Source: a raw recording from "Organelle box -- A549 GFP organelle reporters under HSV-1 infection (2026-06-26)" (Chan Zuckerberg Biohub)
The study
Live human A549 lung adenocarcinoma cells, each well carrying one GFP-tagged organelle marker, are left uninfected or given mCherry-tagged herpes simplex virus 1 (HSV-1) at MOI 3 and imaged by spinning-disk confocal.

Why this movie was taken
It is one field of a systematic collection covering several organelle markers, with and without virus; nobody chose it for what it shows. This is an infected well (B2); other movies with this marker include uninfected fields (well A2). Top left: GFP-tagged H2BC21, a chromatin marker, as a maximum projection that may not span the cells' whole depth. Top right: label-free phase, one plane. Bottom left: the virus's mCherry, which fills infected cells, one plane. Bottom right: Hoechst (DNA), one plane. Seven frames, at 0, 3, 6, 9, 12, 15 and 18 h after virus was added; 0.352 µm per pixel. Fluorescence is shown at reduced size with gamma 0.7 and fixed contrast; the brightest parts can saturate. Bleaching, drift and focus are not corrected. Cells can move, divide or detach unseen between frames.

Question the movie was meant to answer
Do chromatin, cell shape and viral mCherry signal change over 18 h after HSV-1 is added, and if so when and in which cells?

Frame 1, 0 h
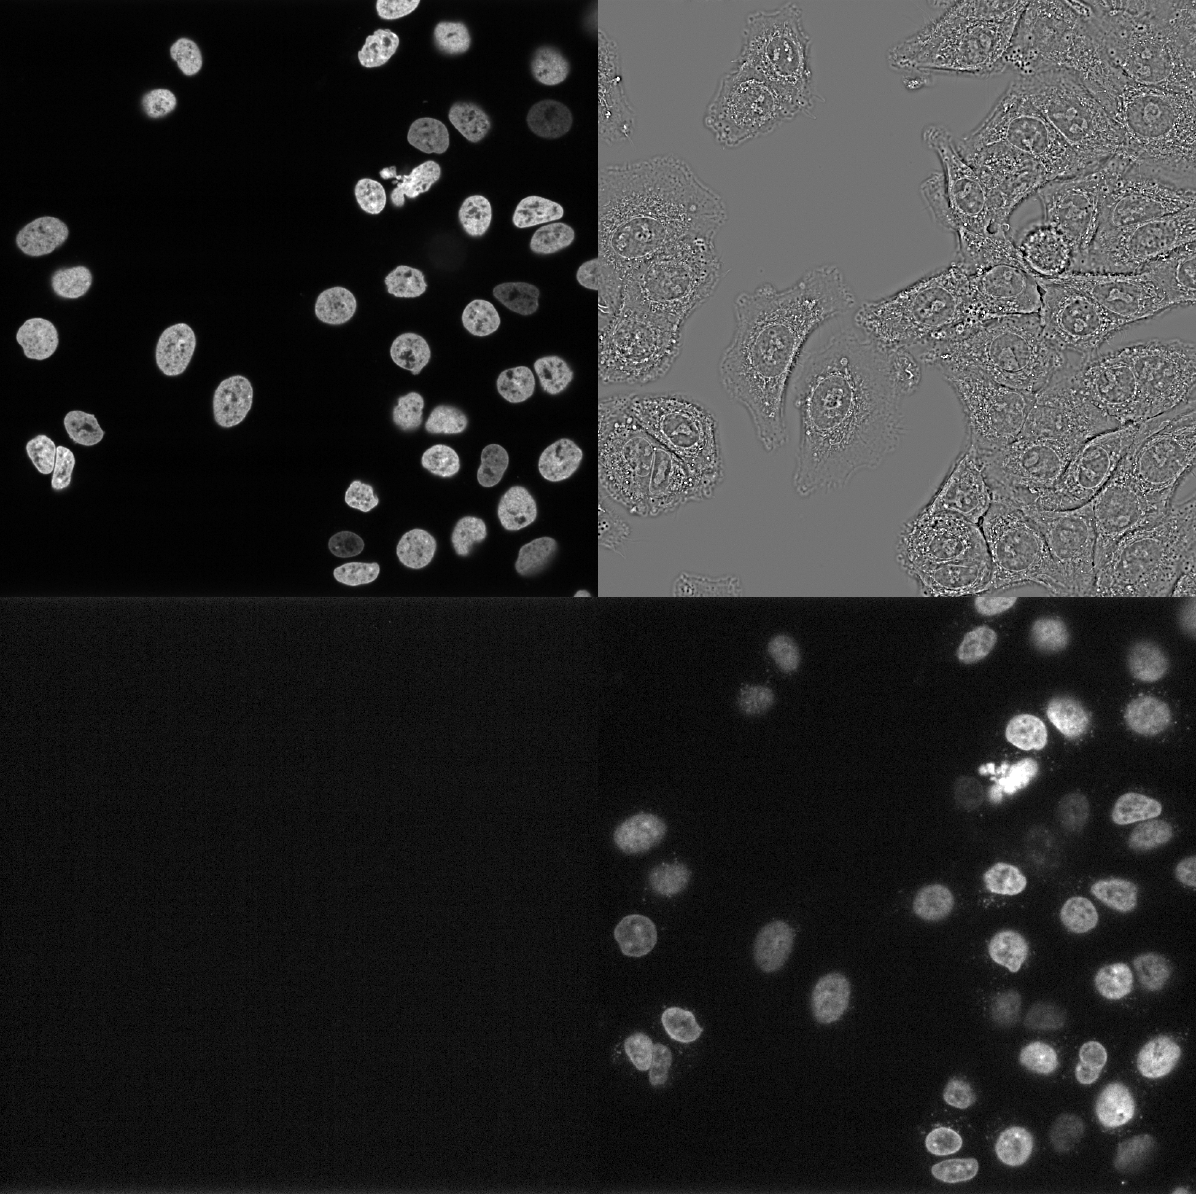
These A549 cells are epithelial-like lung carcinoma cells growing as flat islands and a crowded sheet. Each nucleus packages its DNA around histones, including the GFP-tagged H2B that reports chromatin here. HSV-1 depends on this nucleus: in other work, capsids dock at nuclear pores and release their DNA, which is then transcribed and copied in replication compartments that expand and push host chromatin toward the nuclear edge. At MOI 3, random delivery should leave only about 5% of cells without an infectious particle, though the timing can vary. The movie asks when viral mCherry appears and whether chromatin and cell shape change with it.

At virus addition, the cells show no detectable mCherry, as expected before viral genes are expressed. Most nuclei are smooth ovals in interphase, with H2B and Hoechst spread throughout and H2B-poor holes that match the nucleoli seen in phase. Some nuclei carry much less H2B-GFP but ordinary Hoechst, so they probably express less of the tag. Cells remain well spread, with thin lamellae at free edges. One cell in the sheet is already rounded, and one nucleus is irregular with intensely Hoechst-bright fragments, probably dying. Neither can be attributed to infection this early.

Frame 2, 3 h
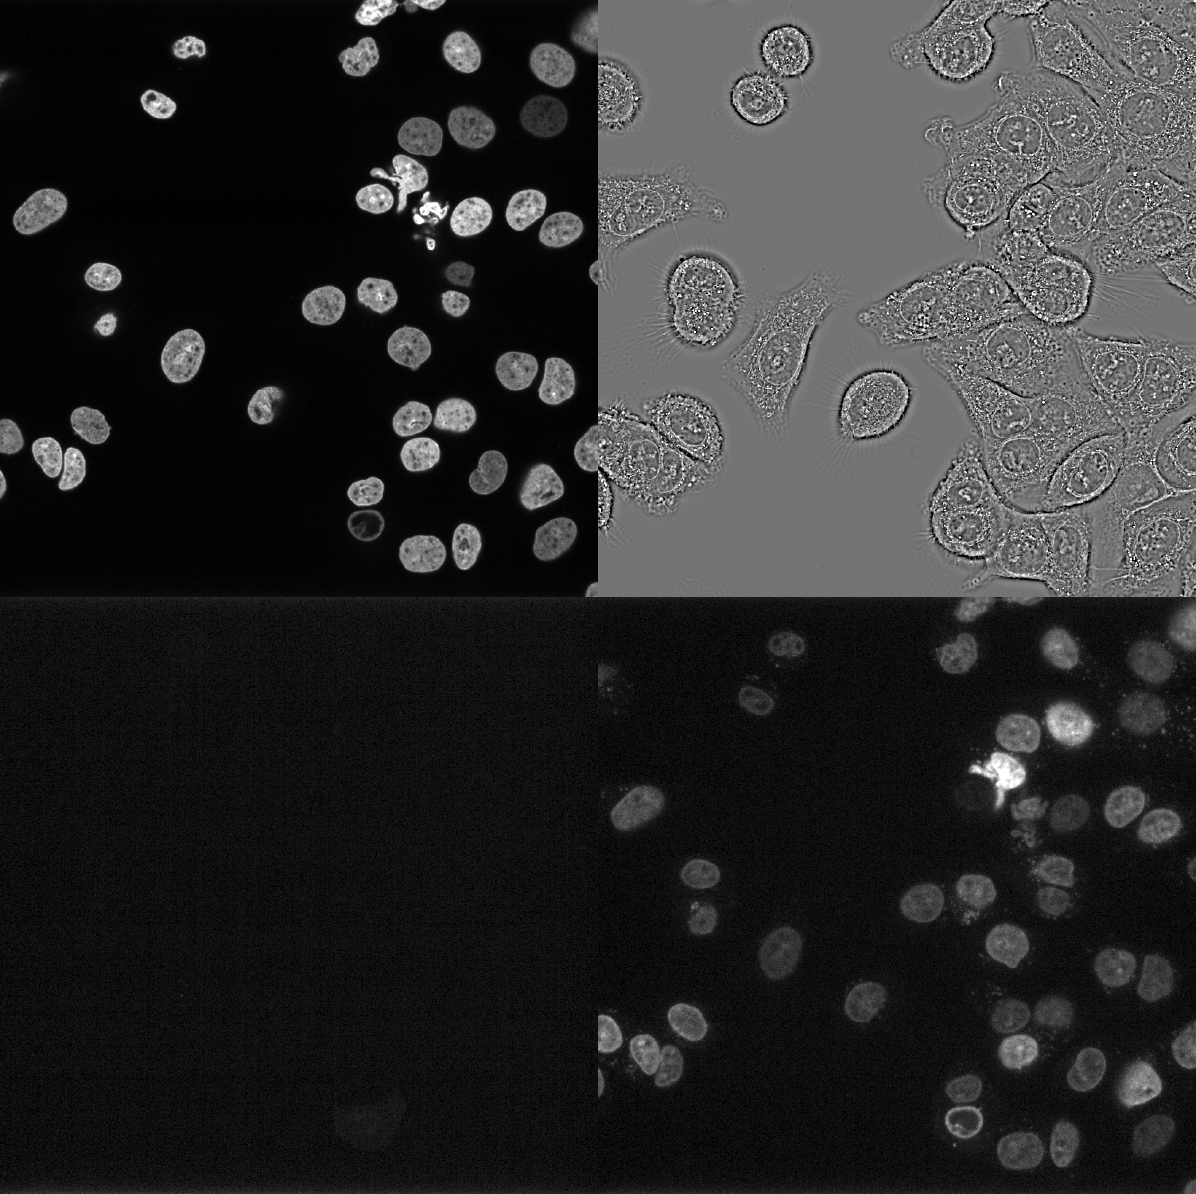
HSV-1 gene expression is now detectable in one cell, at the lower left edge of the sheet, where mCherry faintly fills the cytoplasm. That cell's nucleus has been reorganised: H2B and Hoechst now form a thin rim with little inside, whereas the probable same nucleus, already low in H2B-GFP, had evenly spread DNA at 0 h. This is the pattern expected if a large replication compartment has pushed host chromatin outward, though no viral DNA or protein marker confirms one here.

Several island cells have pulled in their lamellae and rounded, some leaving thin retraction fibres. Their nuclei hold no condensed mitotic chromosomes. In three uninfected fields at this time cells stay spread, apart from a few round ones that are mostly dividing, so handling alone does not explain the rounding; infection below clear mCherry detection, or something else in the inoculum, probably does. In the rounded upper island pair both nuclei already have enlarged H2B-poor holes with at most a trace of mCherry. These could be early compartments, though swollen nucleoli are possible.

Much of the sheet stays spread. New H2B-bright fragments beside the earlier irregular nucleus suggest another death, of unclear cause.

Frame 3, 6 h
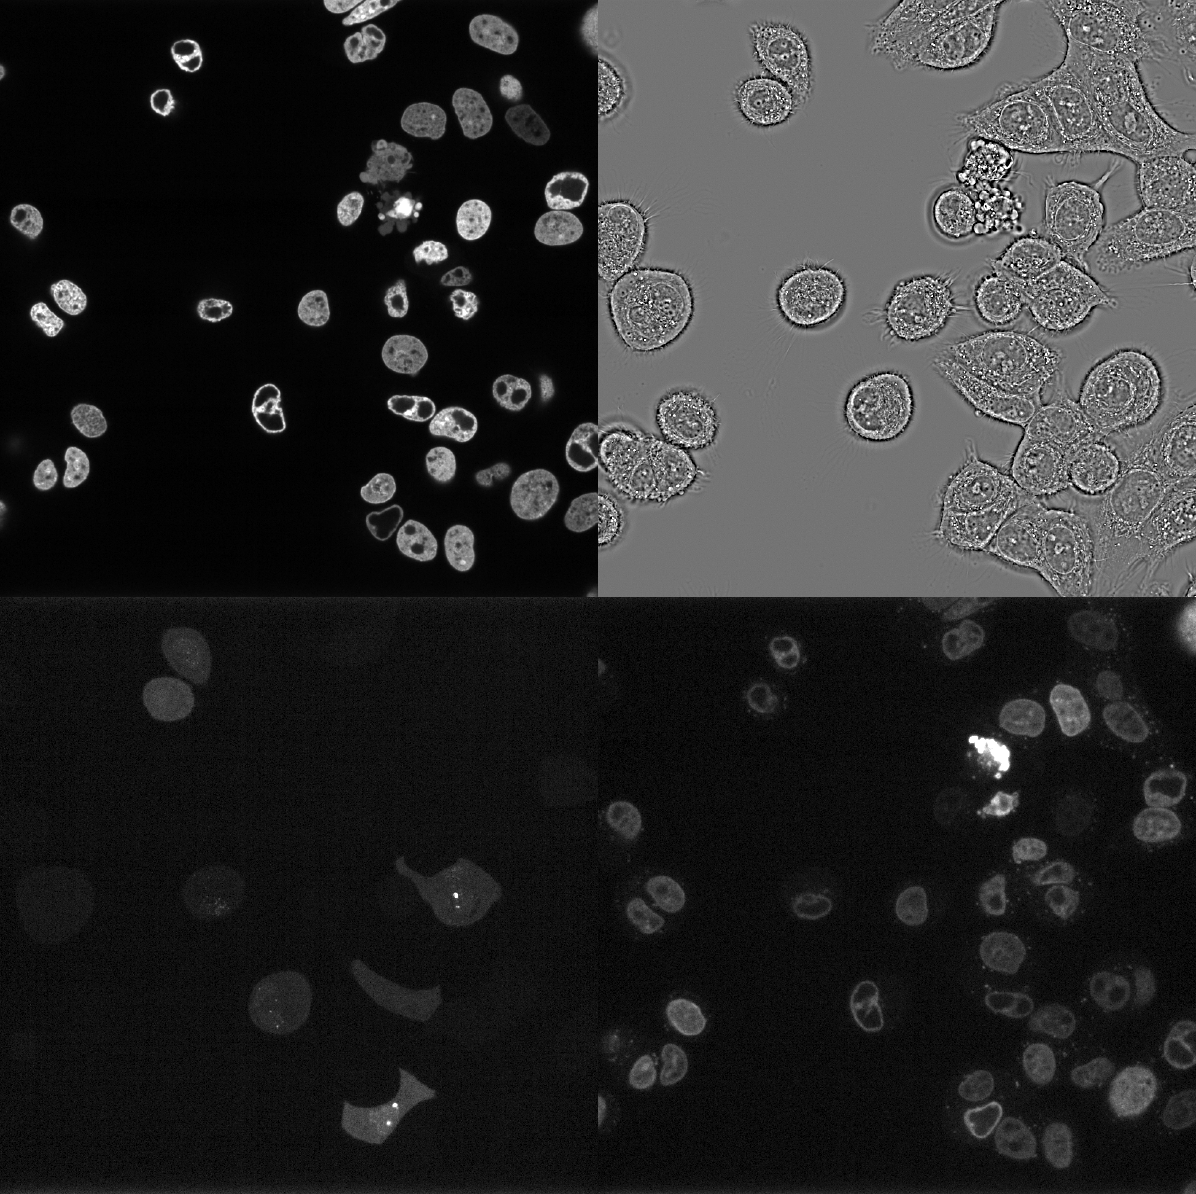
HSV-1 gene expression is now detectable in several cells rather than one, and infection is remodelling their nuclei. mCherry fills at least six more cells, while the first positive cell is brighter. In many of these nuclei H2B and Hoechst have withdrawn from one or more large cavities to the rim and to strands between them, as if replication compartments were growing and merging. In other work, live Vero cells merge small compartments into a large one from about 4 h, as chromatin moves outward (PMC6832731). Neighbours with barely detectable mCherry also have enlarged round holes, so chromatin displacement probably becomes visible before the reporter does; swollen nucleoli could explain some of the smaller holes. The first nucleus stays hollow and is now indented.

Several cells already rounded at 3 h are now mCherry-positive, and uninfected fields at 6 h hold only an occasional round, mostly mitotic cell, which favours infection as a cause of that rounding. But the lower-left island is rounded without clear mCherry or cavities, and one upper cell has elongated again, so shape alone is a poor guide to which cells are infected.

The two dying cells have broken into blebs, consistent with apoptosis, without detectable mCherry; whether virus triggered it is unclear.

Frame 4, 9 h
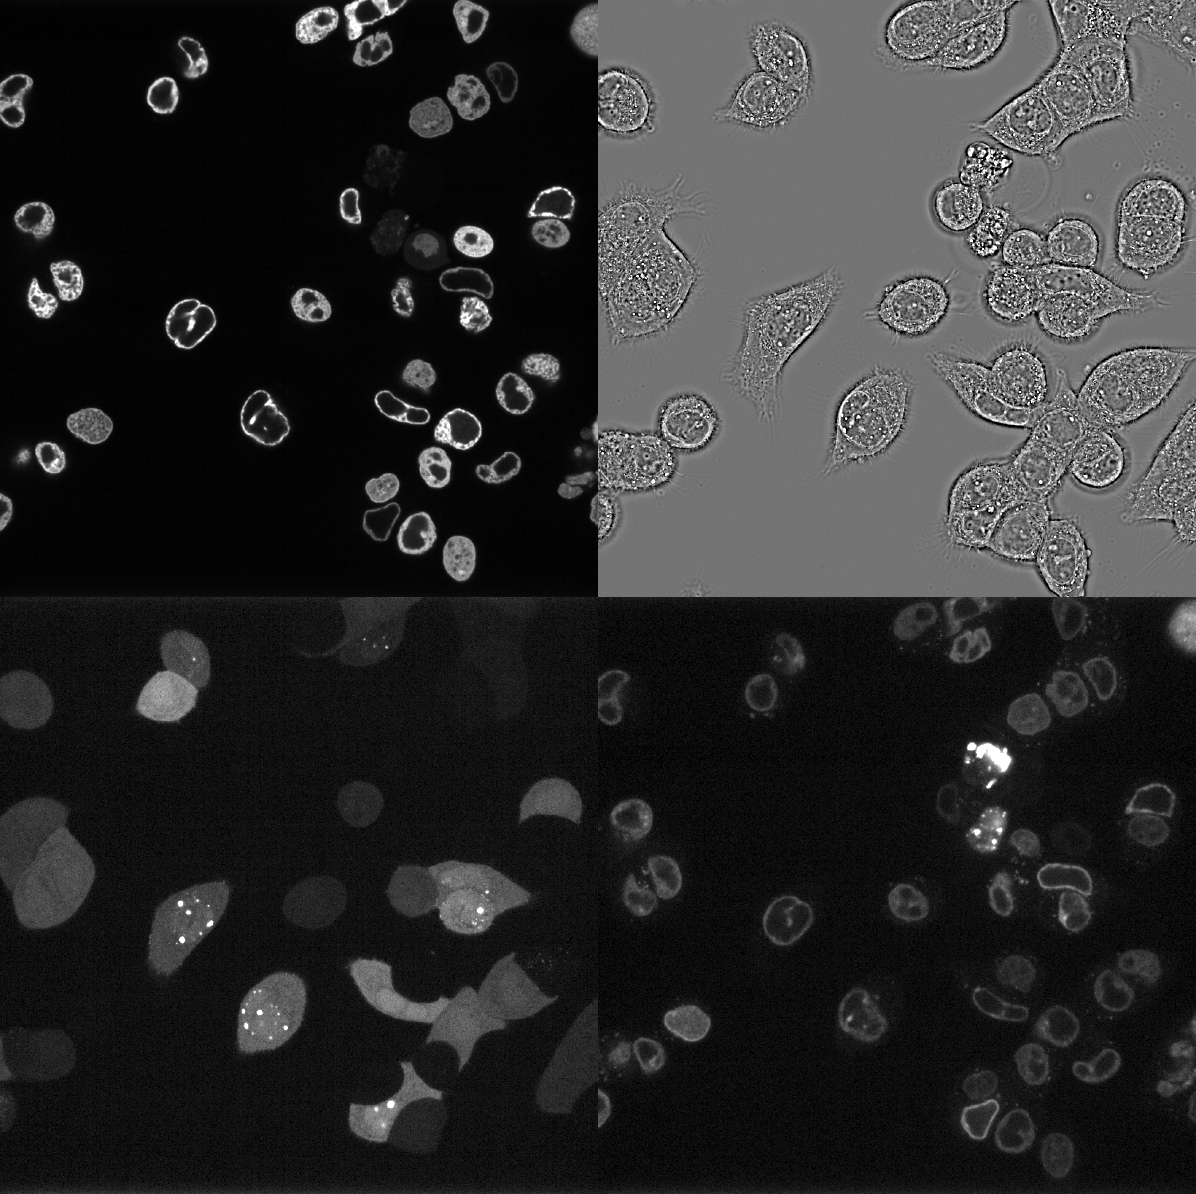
HSV-1 gene expression has become detectable in many cells, and chromatin displacement is deepening. mCherry now marks 20 or more cells, over about a quarter of the field, and is brighter in those already positive. About half the clearly outlined nuclei now have hollow interiors, whereas nearly all nuclei in uninfected fields stay filled. In several that had separate holes at 6 h, H2B and Hoechst line one large cavity, as expected if replication compartments merge. The two isolated central cells have enlarged nuclei reduced to a rim and internal strands. A right-edge nucleus hollow at 6 h with barely detectable mCherry is now clearly positive, supporting chromatin change before the reporter. One bent nucleus at the sheet's right side is hollow in H2B and Hoechst with no mCherry at all.

The two central cells were rounded and have now respread and elongated while infection advanced, so rounding is reversible. Their bright mCherry spots lie inside or against the nuclear rim; whether these are viral assemblies or aggregates is unclear.

A few cells keep evenly filled nuclei without clear mCherry, so timing stays uneven. The apoptotic remnants have lost most H2B-GFP but keep Hoechst. A neighbour without clear mCherry shows diffuse H2B-GFP outside a dim nucleus; it has not blebbed, so death is only one possibility.

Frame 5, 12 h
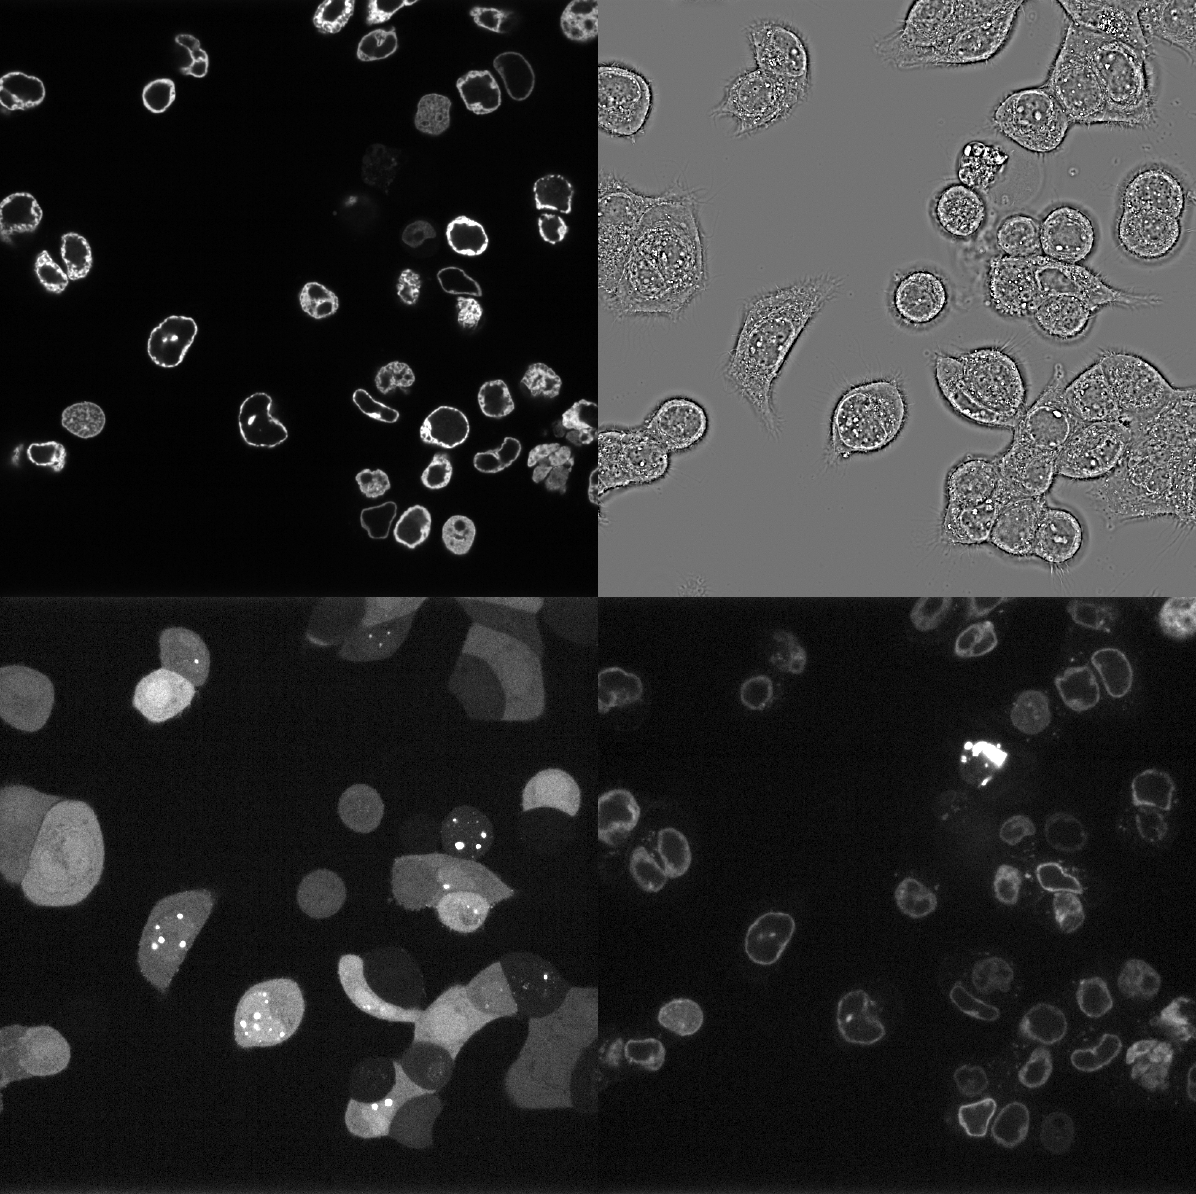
HSV-1 infection now reaches most of the field, and chromatin displacement is moving into nuclei that held out at 9 h. The round cell right of the dying group went from a largely filled nucleus to a hollow one with a bright H2B rim within one interval. Its diffuse mCherry is still weak but bright spots already lie against the inside of the rim, while some brighter cells have none, so the spots do not simply track mCherry level.

In the upper central cell, the strand dividing the nucleus has largely gone, leaving one cavity with compact H2B remnants, consistent with replication compartments merging. A few nuclei without clear mCherry remain filled, as in the uninfected wells, tying chromatin loss to infection rather than time in culture. The bent hollow nucleus still lacks mCherry, so the reporter misses some remodelled cells.

At the right edge, one broad, evenly mCherry-filled cell contains several tightly packed nuclear lobes of unequal H2B and Hoechst, with no mCherry boundary between them. Cells may have fused there, as some HSV-1 strains cause, or one nucleus may have lobed or fragmented.

Most infected cells remain attached, some well spread. One apoptotic remnant has broken up or detached. Its dim-H2B neighbour is intact, has a nuclear cavity and is now faintly mCherry-positive, so it is more likely infected than dead.

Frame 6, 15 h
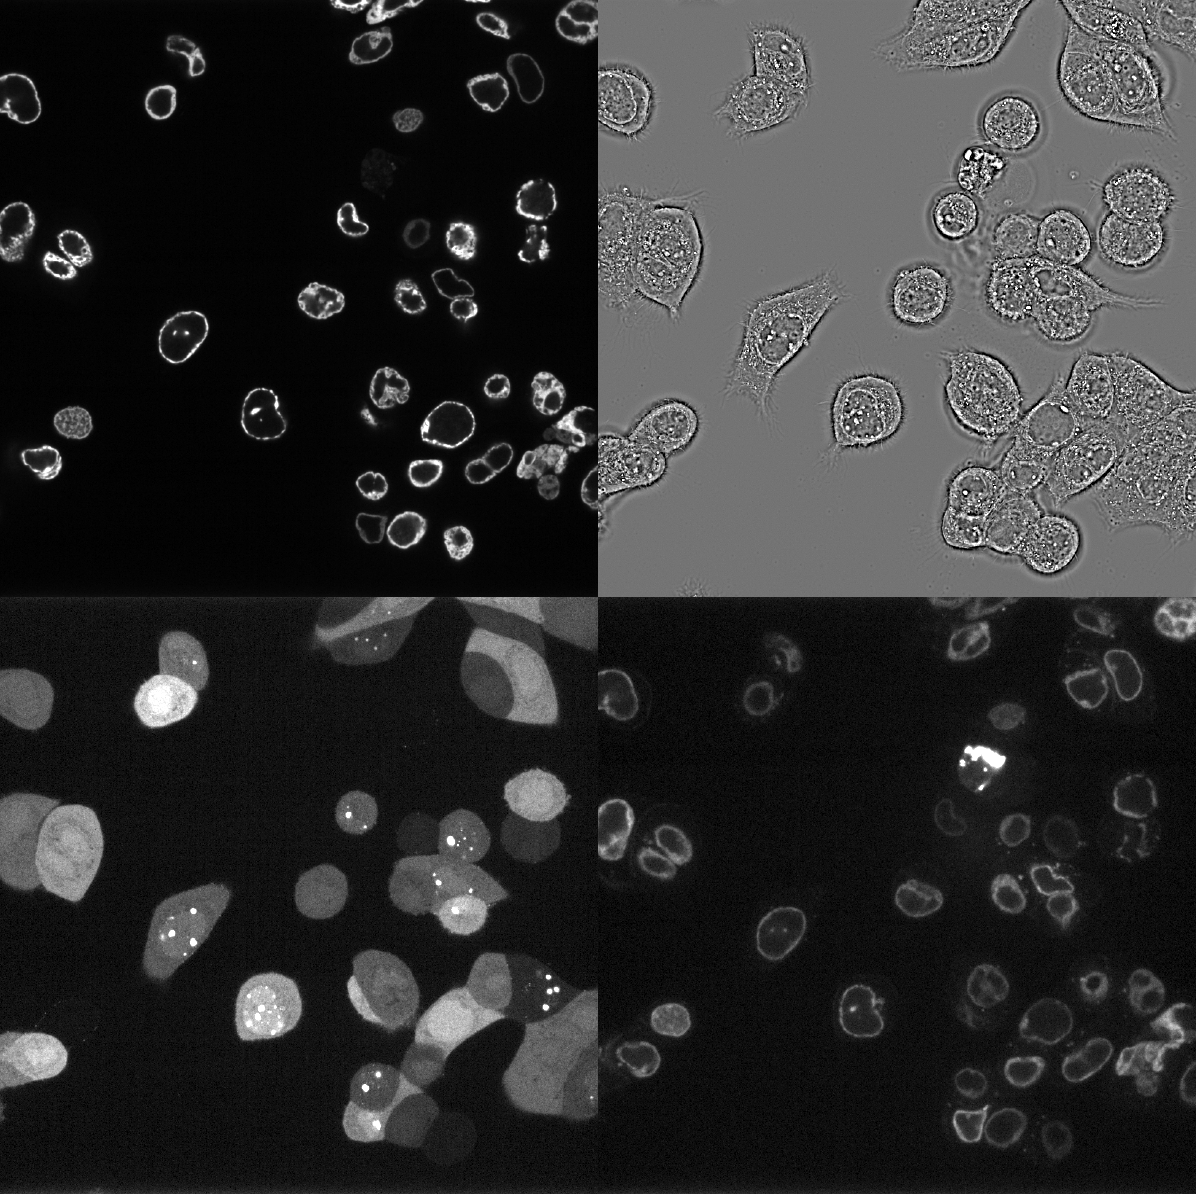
HSV-1 infection is still starting late in a few cells while others reach an advanced state. At the sheet's bottom tip, a nucleus that was mostly filled at 12 h now has clumped H2B around a cavity, yet mCherry is only just detectable. The large round cell above that cluster has become clearly mCherry-positive as its cavities widen. Against it, the bright crescent-shaped cell has shrunk to a sliver, and where its hollow nucleus lay only a small H2B clump with weak Hoechst remains; it may be dying, sliding under its neighbour or merging with it. The bent hollow nucleus still has no clear mCherry. Two filled nuclei also lack it; one belongs to a cell that has rounded up, so rounding still does not identify infection.

In the rounded right-hand pair, the weakly positive cell's nuclear rim has broken into H2B and Hoechst clumps, perhaps early death, though the cell is intact. mCherry spots have appeared or multiplied in several cells, including a dim one, but not in the upper central cell, so neither brightness nor time alone sets their number.

The round cell below the apoptotic remnant shows a hollow H2B crescent; its near-absent signal at 12 h was probably a focus effect. The formerly dim neighbour has a hollow nucleus and clear mCherry, confirming infection rather than death.

